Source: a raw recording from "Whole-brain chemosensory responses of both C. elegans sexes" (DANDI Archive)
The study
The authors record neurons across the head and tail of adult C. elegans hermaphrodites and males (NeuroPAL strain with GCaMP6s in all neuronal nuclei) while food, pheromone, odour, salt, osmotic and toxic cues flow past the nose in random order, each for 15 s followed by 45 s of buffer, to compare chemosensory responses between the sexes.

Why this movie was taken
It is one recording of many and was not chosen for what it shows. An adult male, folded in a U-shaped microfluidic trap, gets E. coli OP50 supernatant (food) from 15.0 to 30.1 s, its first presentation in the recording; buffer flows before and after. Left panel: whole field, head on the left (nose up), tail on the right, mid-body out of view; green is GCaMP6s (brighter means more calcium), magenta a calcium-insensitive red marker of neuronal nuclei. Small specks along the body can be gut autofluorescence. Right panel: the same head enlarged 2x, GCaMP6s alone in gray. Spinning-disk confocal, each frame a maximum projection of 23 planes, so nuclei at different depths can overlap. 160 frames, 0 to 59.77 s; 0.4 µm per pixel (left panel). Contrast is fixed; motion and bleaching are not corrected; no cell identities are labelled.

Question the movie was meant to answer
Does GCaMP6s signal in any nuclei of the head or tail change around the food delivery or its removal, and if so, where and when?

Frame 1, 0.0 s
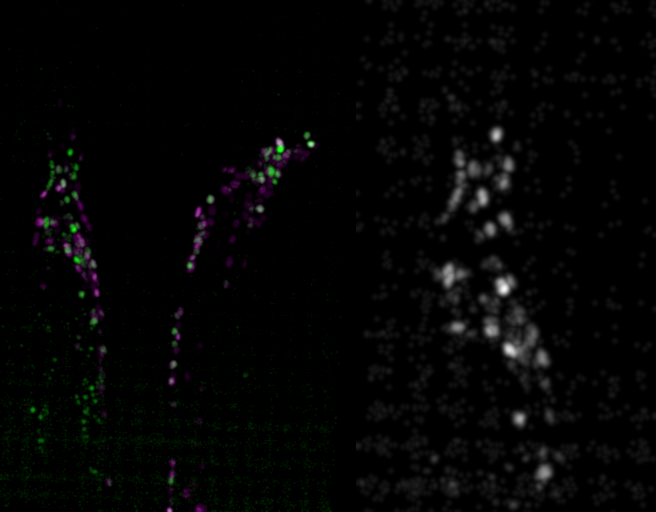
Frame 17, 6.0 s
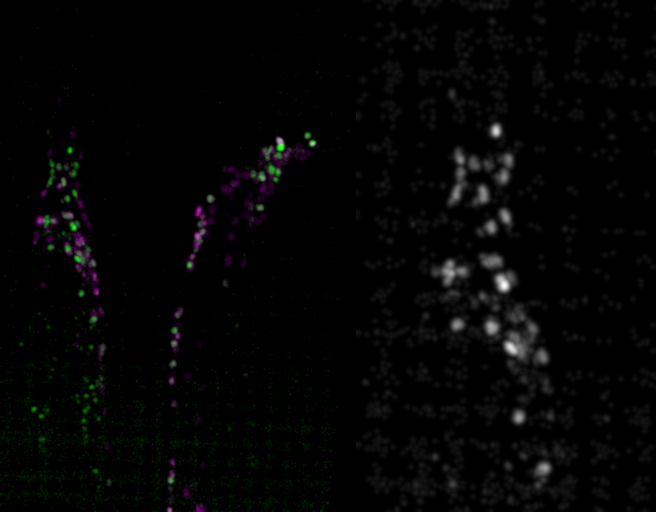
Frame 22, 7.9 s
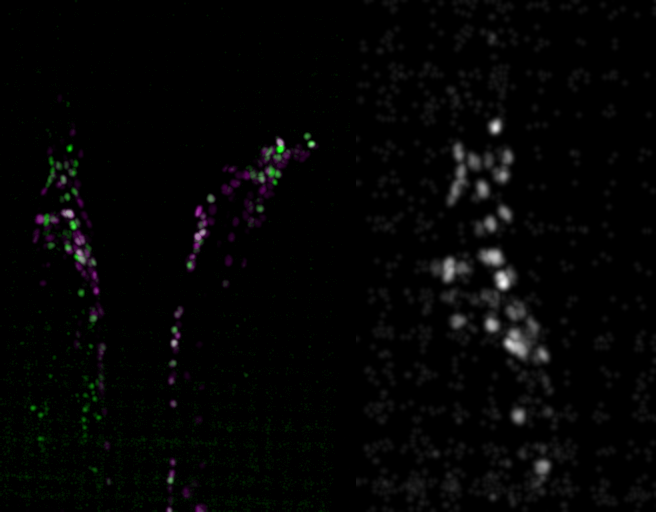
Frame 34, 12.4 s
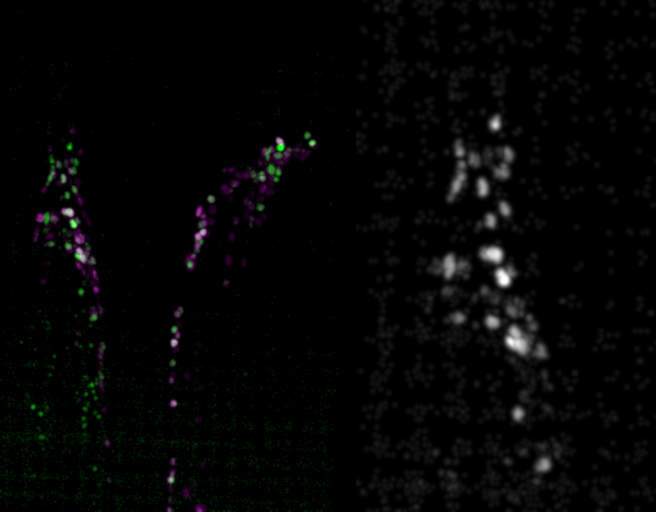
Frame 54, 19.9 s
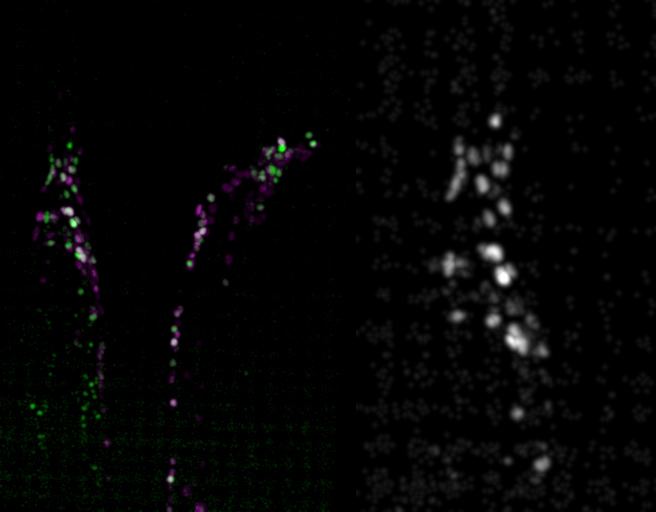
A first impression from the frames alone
The red reference follows activity more strongly than GCaMP6s. Seen in the notes: the red-labelled signal rises and falls in the same cells and directions as GCaMP6s, often by larger factors (about sixfold against about twofold in the food cell), and several events appear only there. A true reference should not do this. Bleed-through alone should give smaller, not larger, fractional changes unless the GCaMP6s panel has a high background. Inference: channels may be swapped or mixed in the file or the rendering. Ratio correction with this channel would distort or invert responses.

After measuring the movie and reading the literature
Calcium and marker colours look swapped
In the six worm movies examined, the signal labelled as a steady red marker changed by a larger factor than the signal labelled as the calcium sensor in 96 of 114 clearly changing nuclei, so the two labels are probably exchanged, although the raw files were not available to prove it.

What could not be done comes first: raw stacks, filters and source paper were unavailable, and the record's wavelengths are blank. An exchange of labels is therefore inferred from the movies.

A nuclear marker should hold steady while a calcium sensor follows activity. Here the channel labelled as marker (R) rises and falls severalfold in head, cord and tail nuclei, and the channel labelled GCaMP6s (G) follows with smaller fractional changes. Among nuclei that clearly change, chosen without favouring either channel, R has the larger fold in 24 of 25 in this male and 96 of 114 in six movies; chosen by G, 38 of 41. Over all usable nuclei, mostly quiet, it is 239 of 379. The observation is real for active nuclei. 'Only in red' is weak, because G often sits on its display floor. Most large events in this clip precede food, but one head nucleus is food-locked.

Which channel leaks into which? In 105 of 130 R-selected nuclei the traces correlate above 0.8, with dG/dR near 0.065, less variable than the brightness ratio itself. Correlation cannot give direction: subtracting R from G, or G from R, works about equally (98 and 94 of 130). Sign can. G minus its share of R is negative in 29 of 130 nuclei; R minus the matching multiple of G in 112 of 130. Many bright, steady G nuclei have little R. This fits a bright sensor leaking about 7% into a mostly static marker. The fit is imperfect: 29 negatives, 14 nuclei made worse by subtraction, and slopes that rise with the G/R ratio (rho 0.45) show that overlap, background or motion also contribute.

The pattern repeats in four of the five other movies: two males given food, a hermaphrodite given copper and one given buffer. The other buffer worm has three changing nuclei and does not discriminate. In both other males a nucleus follows food on and off, strongly in R and more weakly in G.

Could processing have produced it? Colour mixing is excluded. Maximum projection can join nuclei at different depths, and clipping or an unknown pedestal distorts dim G folds; these can cause the scatter, but not readily food-locked, severalfold changes in R. A wrong channel index at rendering could produce everything seen.

I conclude, at about 0.92, that R is GCaMP6s and G a marker. The marker's identity, and whether the archive or the rendering is at fault, are untested; the authors' analysis is not implicated. This is an artefact of labelling. The nearest work opened, on two-channel correction, assumes an activity-free red channel; dividing by R here would distort or invert responses.

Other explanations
(a) Correct labels, GCaMP leaking into red. Predicts R never far below its leak share of G and usually smaller R folds. Against: R-14.7G negative in 112/130, R fold larger in 96/114. For: temporal coupling alone cannot give direction (94/130 vs 98/130). About 0.03.
(b) Correct labels, an unsubtracted pedestal or marker light diluting G. Would lower G folds and could mimic (1), but not why R changes severalfold, nor bright static nuclei in G. About 0.03.
(c) Motion, focus, depth overlap. Scales both channels alike; adds scatter, and the Spearman 0.45 and 11/130 uncorrelated nuclei may be this. Not sufficient for food-locked plateaus. <0.01 as main cause.
(d) Colour mixing in the picture: excluded. A wrong channel index when rendering is not excluded; it is one form of the best explanation.
(e) Photoconversion of GCaMP to red: published red responses are reduced. <0.01.
(f) Marker truly activity-sensitive: about 0.01.
(g) Floor and noise in G: explains many 'red-only' events, not the off-floor nuclei.

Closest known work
Nearest: PMC9518861 (passages opened), two-channel motion correction in C. elegans. Same: GCaMP and RFP traces correlate in single neurons. Differs: correlation there is put down to motion and red is assumed activity-free; here the channel labelled red carries larger, food-locked changes.
PMC4575167 (passages opened): GCaMP converts to a red form with calcium responses of reduced sensitivity. Same: calcium signal in red. Differs: here the response is larger.
PMC11228852 (passages opened): a NeuroPAL+GCaMP6s line; each neuron has GCaMP6s, tagRFP-T and some of tagBFP2, cyOFP, mNeptune. Gives candidate markers only; different strain.
What is left as new: only a probable channel-label error in these six movies, no biology. A search for such errors found no match.

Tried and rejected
First R conversion used full scale 255 instead of 165; corrected. A check failed on an import. Fold changes up to 34x dropped: dim baselines, drift, neighbours. Slopes of 0.045-0.066 from all modulated nuclei were lowered by G at its floor. The R-selected fold count was biased and is now joined by neutral and G-selected counts. The variance-removal test was first used as evidence of direction; the reverse does equally well, so that use is withdrawn. 'About 7%' came from these same movies, so it is a description, not an independent prediction. Cell identities not assigned.

